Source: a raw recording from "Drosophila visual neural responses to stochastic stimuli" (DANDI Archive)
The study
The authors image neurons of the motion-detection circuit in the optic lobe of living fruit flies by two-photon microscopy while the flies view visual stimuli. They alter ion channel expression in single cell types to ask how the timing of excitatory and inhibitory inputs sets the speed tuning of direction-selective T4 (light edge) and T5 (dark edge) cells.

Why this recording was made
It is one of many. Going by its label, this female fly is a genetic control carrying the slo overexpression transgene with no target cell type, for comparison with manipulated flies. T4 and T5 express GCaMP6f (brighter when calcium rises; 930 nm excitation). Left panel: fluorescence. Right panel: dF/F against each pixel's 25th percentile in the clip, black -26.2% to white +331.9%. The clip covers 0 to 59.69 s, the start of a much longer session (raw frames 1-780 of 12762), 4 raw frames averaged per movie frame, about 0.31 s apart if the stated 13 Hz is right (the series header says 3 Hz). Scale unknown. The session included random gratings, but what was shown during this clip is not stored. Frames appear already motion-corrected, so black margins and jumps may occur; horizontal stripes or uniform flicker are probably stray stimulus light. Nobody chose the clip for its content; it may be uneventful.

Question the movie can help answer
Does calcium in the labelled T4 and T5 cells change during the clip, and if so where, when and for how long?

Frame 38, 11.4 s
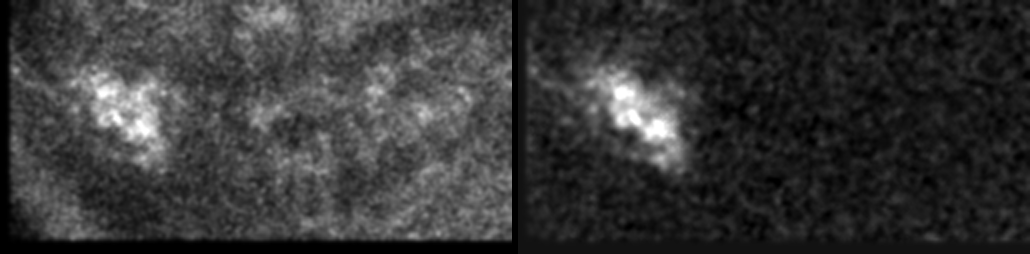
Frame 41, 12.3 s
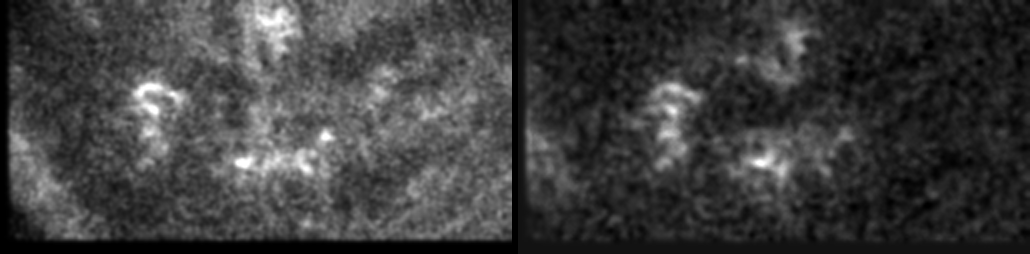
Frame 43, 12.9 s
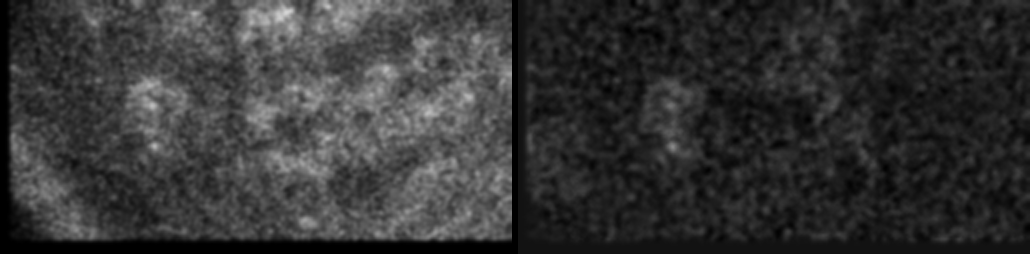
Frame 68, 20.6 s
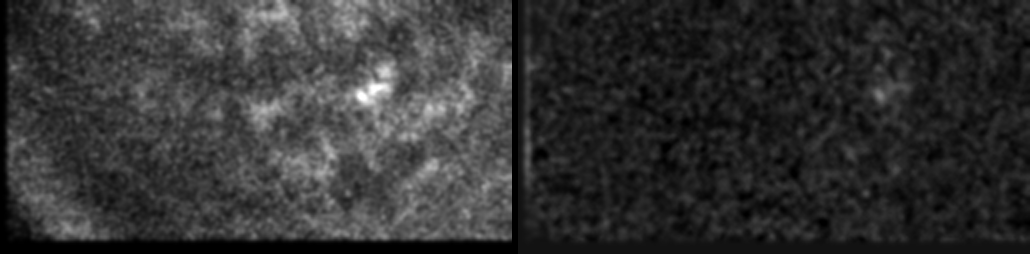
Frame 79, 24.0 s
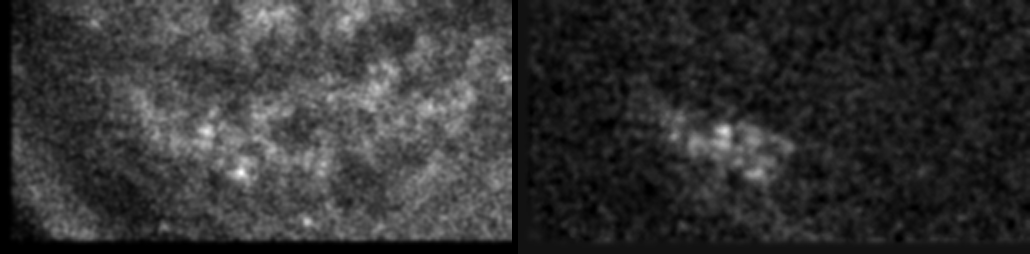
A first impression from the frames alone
The path of co-active thin processes may differ between light-rise and light-fall waves. Seen: after light rises, thin processes or rows run from the active core toward the tissue edge (11.1-11.7, 34.5-35.1, 59.7 s). During falling light, thin strips or strings run obliquely past the lower end of the stem (23.4-24.0, 45.8, 46.5-46.8 s). Known: T4 and T5 neurites arrive from different neuropils. Inference: the two routes could be T4 and T5 neurites, giving an anatomical hint to cell type that the notes did not use. There are only about three examples on each side.

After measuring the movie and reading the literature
Light and dark edges often light different fibres
In fly motion-detecting neurons, some thin fibres brighten only with spreading light and others only with spreading dark, as the known wiring of the two cell types predicts, but about a third of the fibres seen more than once respond to both, and the direction a fibre takes in the picture does not reveal its type.

What speaks against the claim comes first. In this movie only one light-edge path and one dark-edge path survive two line measures. The dark path at f77 fails the measure that tolerates glow and reads higher in light sweeps (2.2 against 3.1-3.2), the string at f150 fails, and f195 is a row of blobs, not the earlier path. A blind comparison of line maps across six movies gave near-zero agreement even within one polarity: 0.064, against 0.008 and 0.020.

T4 cells gather light-edge signals in the medulla's innermost layer (M10), T5 cells dark-edge signals in the lobula's first layer (Lo1), and both end in the lobula plate. If fibres on the way are visible, light and dark sweeps should light different ones.

Seen here: a curved path to the left edge lights in two light sweeps moving in opposite directions (z 12.0; 4.0, near the null maximum of 4.2) and not in dark sweeps (at most 1.8), though dark responses there were about a third as bright, so absence is only moderately tested. A lower path lights in one dark sweep (6.3) and not in others, including a light sweep with a similar core.

Across five movies with traced fibres, 20 of 23 respond. Five respond in one sweep only and say nothing. Of 15 responding in several sweeps, 10 keep one polarity and 5 carry both; one of the 10 contradicts the sweep it was traced in. The fibres were picked by eye and are not independent. A lower-left band is light-only in 3 of 6 movies, not including this one; a bottom-right zone is dark-only in 2 of 6, while another movie shows the reverse. Light-edge fibres leave downward in three other flies, so image direction is no label for cell type.

Known anatomy fits: T4 fibres travel in bundles to M10, T5 fibres in sheets to Lo1, and bundles merge into sheets before the lobula plate, which could produce some mixing. That light-lit fibres are T4 and dark-lit fibres T5 is about 75% likely, mostly on prior physiology. That their routes are separable in these recordings is about 50%. Cell identity and the naming of band and zone are untested: no stain, single-type label or volume exists here. Averaging four raw frames may pair a fibre with a core lit at another moment, and two sweeps per polarity leave room for chance.

The record says nothing of neurite routes, and the paper was not readable. The nearest opened work is the chiasm reconstruction; only the live view of polarity-keeping fibres is left as new. It is a modest lead, to be settled with the full session and T4-only or T5-only labels.

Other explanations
1. Retinal position or chance choice of lit fibres (about 25%). For: position surely picks which fibre lights; few sweeps; in main B2 appears once and 5 of 20 strands are single-sweep; blind test near zero. Against: 10 of 15 multi-sweep strands keep one polarity.
2. Sweep direction (about 5%). For: only two sweeps per polarity. Against: light-only and dark-only strands seen in both sweep directions in other5, other6 and (dark) other2; A is 12.0 and 4.0 in opposite light sweeps.
3. Brightness or glow (about 10%). For: dark left cores are about a third as bright, so A could be missed; the first line measure was masked by glow. Against: B2 absent at f112 beside a similar core; strong dark-only strands in other6 (20.3/10.8).
4. Motion, focus or margin artefact (about 5% overall, higher in other2, where 110 of 195 frames needed shifting by at least 1 px). It could create other2's mixed strands at f87-89 and f112. Line measures in checks used unregistered frames.
5. Another labelled cell, e.g. CT1 in other4, whose band responds to both polarities: CT1 reaches M10 and Lo1; whether that driver adds indicator is unknown.

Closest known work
Nearest opened: PMC6797552 (passages), EM of the second optic chiasm. Same: T4 fibres run in bundles to M10, T5 in sheets to Lo1. Differs: anatomy, no activity. What is left as new: seeing polarity-keeping fibres live in a mixed T4+T5 recording, in a few strands.
PMC6338461 (passages): T4 dendrites in M10, T5 in Lo1, CT1 in both; connectome.
PMC5582866 (passages): calcium imaging of T4 and T5 in the lobula plate with the same polarity split; no match for chiasm or neurite.
PMC8371135 (passages): ON/OFF inputs to T5, Tm9 and CT1 imaged in Lo1.
PMC5047565 (passages): T4/T5 terminals, diagonal motion; no route-based identification in the passages found.
PMC12724164 (title/abstract only, not opened): T4/T5 dendrite morphology.

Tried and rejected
- Dark-edge path B1 and B3 as solid strands: rejected by the glow-tolerant measure.
- f195 as a third light example: rejected.
- The main movie's band as light-edge specific: withdrawn; ON1 z 1.2 and a z 13.7 flash at f95. The separate upper patch of the band does peak at f40 and f112.
- 'Low exit = dark edge' across flies: rejected.
- Blind line-map correlation: near zero, including same-polarity pairs in main, so it shows little power as well as no support.
- First line measure: masked by core glow and position jitter; it gave other6 rbot (traced in ON1) only OFF2 4.4, and marginal values such as B1 ON2 3.2 and other3 left1 OFF1 3.6.
- Other4 polarity map spoiled by frame shifts. First blind-test script failed on a version error.
- Averaging and excerpting: each frame averages 4 raw frames (about 0.31 s) while a wave crosses in about 1.5-2 s, so fibre and core lit at different moments can merge and look connected; a single plane hides fibres leaving it; the 60 s excerpt holds two full sweeps per polarity. These can produce false pairing of fibre with core and a chance split by polarity, but not the curved lines themselves.

